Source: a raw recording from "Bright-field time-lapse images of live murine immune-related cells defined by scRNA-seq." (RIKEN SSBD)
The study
The depositors filmed single live mouse cells, isolated each with an automated cell picker, and assigned its type by single-cell RNA sequencing. One set covers three cell lines (T cell, leukemia, hematopoietic progenitor); the other covers primary peripheral blood mononuclear cells (CD4+ T, CD8+ T and B cells).

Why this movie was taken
It is one of many recordings in the primary blood set, collected to pair label-free images with a sequencing-based identity; it was not chosen for any event. This cell was typed as CD8+ T. Greyscale bright field, one focal plane, Nikon Ti2-E inverted microscope, 20x objective; brightness is optical contrast and depends on focus, not a reporter. One panel, 30 frames, 1 min apart, 0 to 29 min. The field is 32 x 32 µm, enlarged fourfold (bicubic) from 100 x 100 pixels to 0.08 µm per pixel, so fine detail is limited. Contrast is fixed; no frames were dropped or averaged. The crop appears re-centred on the cell in each frame (inferred), so travel cannot be read. No treatment, stimulus or control is recorded; medium, temperature and substrate are unknown.

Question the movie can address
What do the outline, size and optical appearance of this cell do, if anything, over 29 min?

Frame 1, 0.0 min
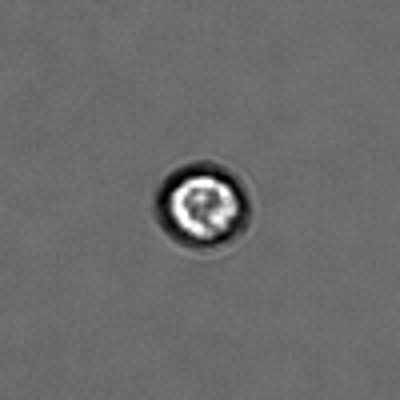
This is a single mouse CD8+ T cell from blood, the lineage that becomes cytotoxic once its receptor recognises peptide on MHC class I. In other work, resting cells of this kind are small spheres: a compact nucleus fills most of the volume, leaving a thin rim of cytoplasm with a few mitochondria. A contractile actin cortex under a folded, microvillus-bearing membrane holds them round, and chemokine or integrin signals can break that symmetry within minutes into a leading edge and a trailing uropod. Ion pumps set cell volume, so swelling, shrinkage or blebbing would point to failing homeostasis or death. With no stimulus recorded, the movie asks how far one isolated cell changes its outline, size and optical texture in 29 min.

At the start the cell is rounded and unpolarised, roughly 7–8 µm across to the outside of its dark rim, which fits a small, probably resting lymphocyte. Its outline is nearly circular, very slightly angular, with no resolved lamellipodium, uropod or bleb, and the strongly refracting body suggests an intact membrane. The mottled centre and a brighter patch toward one edge may reflect chromatin, an indented nucleus or organelles, but the focal plane shapes this pattern too, so neither nucleus nor viability can be assigned from one frame.

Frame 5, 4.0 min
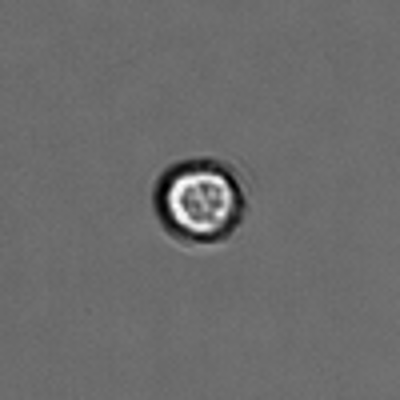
The T cell keeps its rounded, unpolarised state: over four minutes it extends no lasting front or uropod, and its diameter stays near 7–7.5 µm, with differences too small to separate from focus. Cortical tension and volume control are therefore probably holding steady, and nothing yet suggests activation-driven spreading or death.

The membrane edge may be less quiet. At 1 min the rim is briefly ragged, with tiny irregularities on one side that are smoothed by 2 min, and it is slightly uneven again at 4 min. Small, short-lived folds or microvillus clusters could do this, but individual microvilli are below the resolution here, and one-minute sampling cannot follow them.

The interior pattern differs in every frame, and the large bright patch has given way to finer mottling with a small bright spot near that edge. This weakens its reading as a fixed nuclear indentation, unless the cell rolled; organelle movement or focal drift would also fit.

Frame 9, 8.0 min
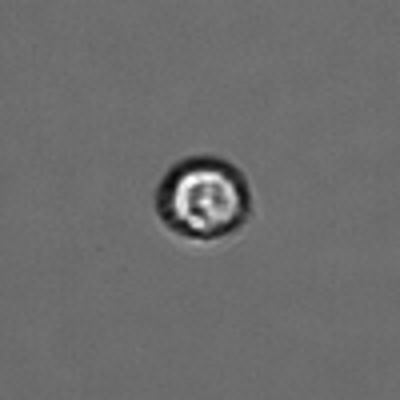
The T cell stays rounded through 7 min, then shows a mild asymmetry at 8 min: it is about 7.5 µm long and 6.7 µm across, with slightly angular contours and a broader, uneven rim on one side. A local relaxation of the actin cortex could let cytoplasm or folded membrane bulge there, as happens early in lymphocyte polarisation in other work. One frame cannot establish that, and a cell that rolled or tilted would look similar. No lamellipodium, uropod or distinct bleb is resolved.

The edge irregularity recurs and changes place. One flank is rough at 6 min and smoother at 7 min, but at 7 min the dark rim is thin and broken on the neighbouring flank, down to about 0.5 µm against a mean near 1.1 µm, with the bright body lying close to the edge; by 8 min the rim has closed there. Short-lived surface folding fits, as does a small tilt of the cell that brings its body nearer one side.

Inside, fine mottling at 5 min gives way to coarser dark spots at 6 and 7 min, then to a dark spot beside a bright patch near the edge at 8 min. Organelles clustered beside the nucleus could turn into view this way, but the bright inner ring also weakens at 6–7 min, so a focus change probably contributes. The size gives no clear sign of swelling or shrinkage.

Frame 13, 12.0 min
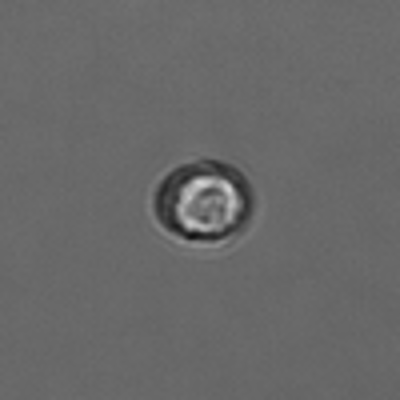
The T cell rounds its outline and then lengthens again, while its margin stays broadest on nearly the same flank. At 9 min the outline is nearly circular, which argues against steady elongation from 8 min, yet the rim remains thick on the flank that was broad at 8 min, and it is still thickest on that side through 12 min. At 12 min the cell is clearly oval, about 7.8 by 6.5 µm, its refractile body sits about 0.3 µm off-centre, and the broad margin reaches nearly 2 µm. So the elongation reverses, but a one-sided margin lasts several minutes: a shallow bulge or thin cytoplasmic skirt could persist there. A fixed tilt of the cell or of the illumination would also favour one side, and a weaker bias the same way was already present earlier.

The margin is not static. A paler zone opens on one shoulder at 10 min, faint contours lie outside the dark rim at 11 min, and fine lines cross the broad flank at 12 min. Shallow membrane folds, perhaps with weak cortical actin remodelling, could produce this. Contrast falls steadily over the interval, so focal drift or a change in cell height also contributes, though defocus alone would not readily make the margin one-sided. The small lengthening is therefore not evidence of swelling, and no distinct bleb or uropod appears.

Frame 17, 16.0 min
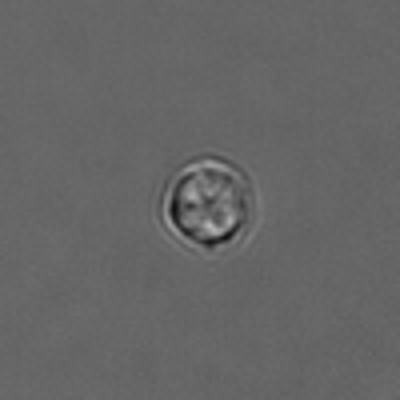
The T cell's margin becomes its most changeable part, with a one-sided extension that shifts around the edge and is gone within about two minutes. The outline is nearly round at 13 min, though the rim is still broader on the same flank as at 12 min. At 14 min a smooth, blurred crescent about 1 µm wide lies outside the body on the adjoining shoulder, and at 15 min a similar crescent is centred roughly 70° further round. By 16 min it has largely gone, leaving a rounded cell with a tiny pointed tip at the opposite edge.

The order suggests one bulge moving in one direction around the cell, as a broad bleb or thin actin-driven sheet might. In other cells, blebs are drawn back over about 1–2 min as a new cortex contracts inside them (PMC4632591), which matches the speed. One fixed bulge carried round as the cell rolls would look the same, and one-minute sampling cannot separate these. Either way, the extension does not settle into a lasting pole. The tip may be a membrane fold or retraction point, but not an established uropod.

Between 13 and 14 min the thick dark rim and bright inner ring give way to a thin dark edge about 6 µm across with a bright band outside it, and the coarse internal mottling sharpens. Focus or cell height has therefore probably changed, and the thinner rim is not evidence of shrinkage.

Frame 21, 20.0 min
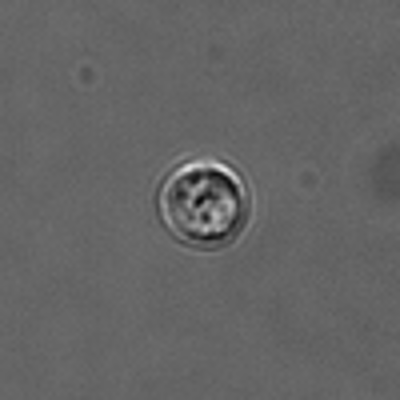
The T cell recovers a compact, round, unpolarised form, so the cortex seems to pull small deformations back in rather than build on them. The pointed tip is gone by 17 min, which makes it a transient fold or retraction point, not the start of a uropod, and no broad crescent re-forms. Smaller irregularities continue: a faint bump on one flank at 18 min, then a nick with a tiny projection on the opposite shoulder at 19 min. Both are largely smoothed by 20 min, and brief membrane folding or weak blebbing would fit.

The interior rearranges every minute, from a bright inner ring at 18 min to coarse dark spots at 20 min. Organelles may be moving, but rolling and focus changes could rearrange the pattern without internal transport.

The dark-rimmed body stays near 6 µm across from 16 to 20 min. That is less than the earlier 7–7.5 µm, but the altered focus shifts the apparent edge, so shrinkage cannot be claimed. Steady size within this interval gives no sign of progressive volume loss.

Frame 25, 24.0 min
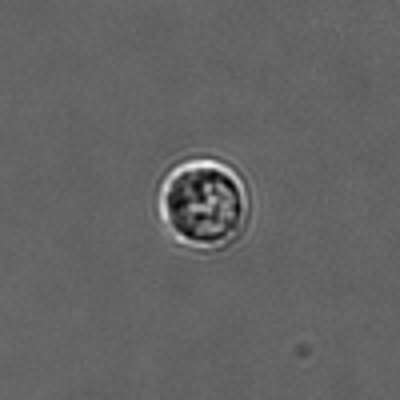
The T cell keeps a compact, unpolarised form while its surface makes only small, local changes. A narrow notch interrupts one shoulder at 21 min and is gone by 22 min, again suggesting a brief membrane fold or tiny protrusion that the cortex smooths out. A second irregularity, on the opposite flank, lasts slightly longer: the edge is interrupted at 22 min, looks creased at 23 min and is still broken at 24 min. A shallow fold or small bleb held there would fit, but so would separate folds forming close together. No uropod or lamellipodium grows from it, so it is not evidence of a polarity axis.

The interior pattern still reshuffles every minute, without a structure that can be followed reliably, so organelle transport remains unseparated from rolling and focus.

The dark-edged body stays near 6 µm across, or about 7 µm including the bright band around it. That supports the view that the earlier size difference reflected focus and where the edge was drawn. There is no sign of progressive swelling, shrinkage or extensive blebbing, so volume control probably remains intact.

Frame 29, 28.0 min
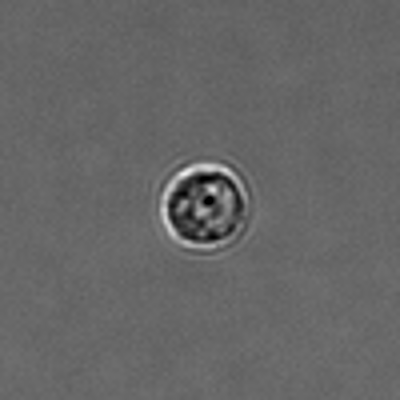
The T cell smooths out the flank irregularity that began at 22 min, but only briefly: its edge is still stepped and interrupted there at 25 min, is continuous on that flank at 26 min, and is scalloped again on the same flank at 27 min, with a tiny projection. By 28 min that flank is smooth, while a weak break appears on another. Repeated disturbance of one stretch of edge, with recovery in between, fits a shallow fold or small bleb that cortical tension draws back and that re-forms where the membrane is loosely held. Rolling could hide and return one fixed mark, so a local weak point is a guess. The outline is slightly angular at 27 min, but no front or uropod forms.

Inside, a dark spot near the centre is faint at 26 min, elongated at 27 min and compact, just under 1 µm across, at 28 min. It may be one structure, such as a nucleolus, vesicle or organelle cluster, coming into focus, but its identity and continuity are uncertain, and focusing of light by the rounded cell could contribute.

The dark-edged body remains near 6 µm, giving no sign of sustained swelling or shrinkage.

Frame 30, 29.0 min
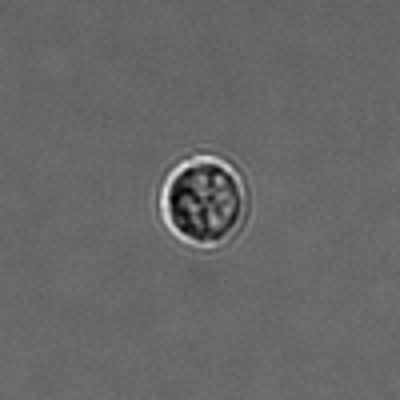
The T cell ends the recording rounded, only slightly oval, and still unpolarised. At the crest of the bright band it measures about 6.9 by 6.3 µm, an elongation little greater than a minute or two earlier and weaker than those at 8 and 12 min. A small cortical deformation, a tilt or measurement scatter is therefore more likely than commitment to an axis, though no later frame can test this. The flank break seen at 28 min has closed, while a slight step appears on another shoulder, which fits continued brief membrane folding.

The central dark spot is now smaller and fainter, and a curved dark band lies on one side. The spot may have left focus, so it still cannot be identified as a nucleolus or organelle.

Across 29 min the cell repeatedly deforms and recovers, without sustained swelling, shrinkage, extensive blebbing or a lasting front. That fits a resting lymphocyte with an intact cortex, but outline alone does not prove quiescence or viability.

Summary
This CD8+ T cell behaves like a small, weakly adherent lymphocyte. In other work, a contractile actin cortex under tension keeps such cells round, a folded membrane supplies spare surface, and ion transport holds volume. Here the cell starts nearly circular, 7–8 µm across, and never develops a lasting front or uropod. It becomes slightly oval at 8 min, rounds by 9 min, and elongates more clearly at 12 min, while its margin stays broadest on nearly the same flank from 8 to 13 min. That margin is most changeable at 14–16 min: a blurred crescent about 1 µm wide lies on the adjoining shoulder at 14 min and roughly 70° further round at 15 min, and a tiny tip appears at 16 min and is gone by 17 min. Smaller notches and creases then come and go; the longest lasting occupies one flank from 22 to 25 min, is smoothed at 26 min and returns at 27 min. The cell ends only slightly oval. Cortical tension pulling back small folds or blebs probably explains this pattern, but no label shows actin or myosin, and a rolling cell could mimic some changes.

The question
The movie answers partly. The outline is clearest: the cell stays rounded and unpolarised, with mild, reversible deformations at 8, 12 and 14–16 min and brief surface marks later; the small elongation at 29 min is within the usual scatter. Another CD8+ cell filmed the same way keeps an elongated form with a knob at one end, so lasting polarity would have been visible here. Size shows no sustained trend within either optical state: 7–7.5 µm to the outside of the dark rim until 13 min, and close to 6 µm at the dark edge from 14 min, or about 7 µm with the bright band outside it. Because the optical edge itself changed, a small volume change cannot be excluded. Optical appearance changes strongly: contrast fades from about 6 min, and between 13 and 14 min a thick dark rim with a bright inner ring gives way to a thin dark edge with an outer bright band. One focal plane cannot separate internal reorganisation from rolling or focus.

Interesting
First, the shift from a broad flank to crescents at 14 and 15 min could be a bleb or thin sheet travelling around the cortex. A CD4+ cell in the same data set pushes out larger, unmistakable bulges on different flanks over minutes, so primary T cells can do this here. Confidence for this cell is low, because rolling would look similar. Imaging every second with labelled membrane and F-actin, with and without myosin inhibition, would test this.

Second, most surface marks vanish within about a minute, but one flank is disturbed from 22 to 25 min and again at 27 min. It could be a stretch of weak membrane–cortex attachment where a fold or small bleb re-forms. That the edge recovers is moderately certain; the cause is not. Fast three-dimensional membrane imaging, with ezrin or moesin labelled, could show whether one structure persists.

Third, the switch in rim optics at 13–14 min could reflect the cell rising, settling or altering its contact with the substrate, or focus drift. Two other recordings, one of a CD8+ and one of a CD4+ cell, keep a dark rim and bright body for most or all of 29 min, so the switch is not common to every recording, but this does not separate cell height from focus. Z-stacks with reference beads, plus quantitative phase imaging for dry mass and volume, would separate these.

